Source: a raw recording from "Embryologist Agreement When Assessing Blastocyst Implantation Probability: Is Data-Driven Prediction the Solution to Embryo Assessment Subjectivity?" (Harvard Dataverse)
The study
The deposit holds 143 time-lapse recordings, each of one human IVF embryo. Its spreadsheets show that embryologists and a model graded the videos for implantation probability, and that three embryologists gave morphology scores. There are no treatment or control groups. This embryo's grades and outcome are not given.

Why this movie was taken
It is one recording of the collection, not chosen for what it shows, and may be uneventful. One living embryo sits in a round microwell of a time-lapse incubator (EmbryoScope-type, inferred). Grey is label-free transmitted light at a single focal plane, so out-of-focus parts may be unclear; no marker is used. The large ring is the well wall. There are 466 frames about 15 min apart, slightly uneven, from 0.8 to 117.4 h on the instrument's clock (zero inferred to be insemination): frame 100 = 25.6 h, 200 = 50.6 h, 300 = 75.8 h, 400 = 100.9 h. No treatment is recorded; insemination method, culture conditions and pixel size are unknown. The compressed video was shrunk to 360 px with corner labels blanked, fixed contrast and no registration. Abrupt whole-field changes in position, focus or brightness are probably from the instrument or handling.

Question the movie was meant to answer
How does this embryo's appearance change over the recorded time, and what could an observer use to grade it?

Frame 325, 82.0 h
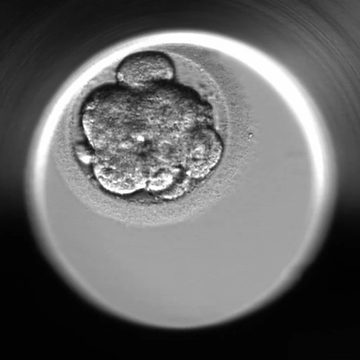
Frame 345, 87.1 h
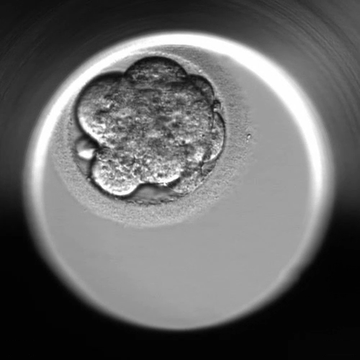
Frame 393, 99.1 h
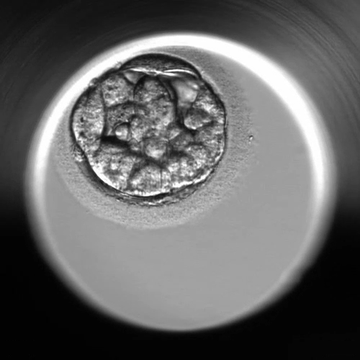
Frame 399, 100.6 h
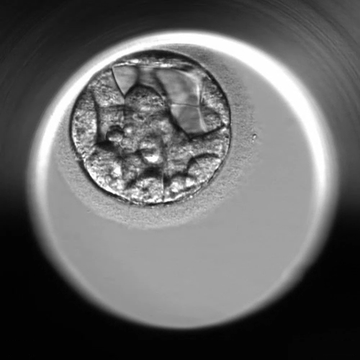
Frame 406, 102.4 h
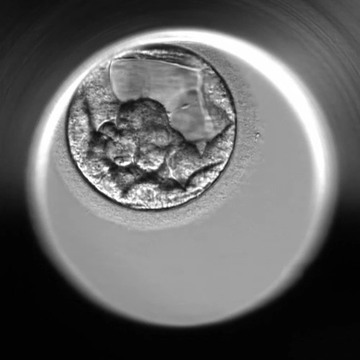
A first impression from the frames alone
The first large cavity opens beneath the cell that compacted last. Seen: the top blastomere pops out on a narrow neck at 82.0 h, spreads back as a cap by 84.0 h, and stays a distinct dome at 87.1-94.1 h. The widest fluid spaces at 99.1 and 100.6 h lie under this cap, which stretches into a thin sheet. Established: in mouse embryos, pumped fluid separates cell contacts and the position of the final lumen depends on differences in adhesion and contractility. Inference: the weak or late contact under this cell was the easiest to part, so its compaction history may have set where the blastocoel began and placed the inner cell mass opposite. The notes describe both events but do not link them.

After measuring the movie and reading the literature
A main cavity opens under a bulging cell
In this one human embryo the fluid space that grew into the main cavity opened beneath a surface cell that had bulged out for hours, but other gaps opened as early or earlier and the bulging cell was rearranged just before, so the film does not show that its late flattening set the place.

Two tests that the claim needs could not be run, and one came out against it. The cap cell cannot be followed through a sudden rearrangement at about 95.5 h, and four embryos are too few to test an association. The timing test went against 'first': another gap opened as early as the one beneath the cap.

What is seen in this one embryo is as follows. A top blastomere is low at frame 323, rises as a dome at 324 and stands proud before spreading as a cap. Its base is nearly as wide as the cell, so 'narrow neck' is overstated. A dome remains there until about 95 h. A clear wedge is visible under the right part of the cap from frame 387-389, a left wedge follows, and the two join as the cap thins into the main cavity. The inner cell mass ends roughly opposite.

Against the reading: a slit on the left is 87-96% dark by frames 388-390 and begins by 385, and dark gaps elsewhere at 374-378 precede the wedge by 2-3 h. Between frames 378 and 379 the in-focus cap shrinks from about 74 to 50 px while a blurred dome replaces its left half; the background hardly moves, so this is the embryo. Other lobes still bulge at 372-386. The largest detected clear patch lies by the cap's right edge. The cap covers about 16-17% of the outline, so one match, chosen after the event, is weak.

None of three other recordings repeats it cleanly. RYUT_1198 has a late left cell over a cavity, but its first gaps lie deeper and low, and other lobes bulge late. NUTV_830 is ambiguous; XVBY_597 cannot be scored and leans against.

Projection and averaging played no part. A single focal plane could hide an earlier cavity and alter apparent cap width, and shrunken compressed video could hide small gaps; neither makes the later cavity itself.

The simplest account is known in mouse: many fluid pockets, preferentially at the bases of outer cells, merge into one (PMC6912163, opened). What is left as new is a human label-free example; cause, adhesion and compaction order are untested. The record does not mention cavity position, and the source paper could not be read.

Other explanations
(1) Late or weak contact under the cap biased the cavity site (about 10%). For: coincidence of place; a bright smooth line at the cap base from f366-376, 3-5 h before the wedge. Against: cap identity uncertain across f378-379, left slit and central gaps as early or earlier, no clean repeat in 3, cap covers 16-17% of the outline, adhesion not measured. (2) The rearrangement or division at about 95.5 h loosened contacts here (about 12%). For: it precedes the wedge by about 2 h, and the wedge appears at the right edge of the reshaped cap. Against: blurred lobes mainly on the left; no nuclei or furrow resolved; gaps at f374-378 are earlier. (3) Single-plane selection: the first cavity may lie out of focus (about 8%). For: one plane, blurred cells at f379-386. Against: the later cavity is continuous with this wedge in plane. An instrument jump is excluded for f378-379.

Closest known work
NEAREST OPENED: PMC6912163 (passages): mouse; microlumina at cell interfaces throughout the embryo, then multiple pockets preferentially at trophectoderm cell bases that coalesce. Same: several pockets, the main one under an outer cell. Differs: mouse, and the passages read do not test compaction order. LEFT AS NEW: only a label-free human example in which the dominant pocket lies under a late-bulging cap; the link to compaction order is untested. Others: PMC8096435 (opened, passages): mouse; cites Dumortier 2019 that contractility differences between inner cell mass and trophectoderm guide fluid away from inner contacts; concerns cell type, not time of compaction. PMC10656516 (opened, passages): vesicle model of hydraulic fracture of adhesions; no embryo site data. PMC9883889 (opened, passages): human time-lapse; exclusion or extrusion common (153 of 281 morulae partial); here the cell or a descendant is kept; passages read do not address cavity site. PMC3088645 (opened, passages): simulated mouse blastocyst, cavity imposed. Dumortier 2019 was seen only as a citation.

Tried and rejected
Automatic outline tracking by texture: followed the zona or cut through the cap, discarded. Automatic smooth-area detection: finds the cavity at f394-402 in the main movie, misses the earlier wedge and the visible RYUT cavity; its negative results are not used. Fixed-ROI timing of the cap wedge, left slit, low and central gaps with a cytoplasm control: shows the left slit as early as the wedge; fixed ROIs are only rough because cells move. Cap volume not relied on because its base is unclear. Jump artefact at f378-379 tested and rejected. Tests that could not be run: tracking the cap's identity through f378-379 (15-min step, single plane, no nuclei), contact adhesion, and an association test across embryos (only 3 others opened).

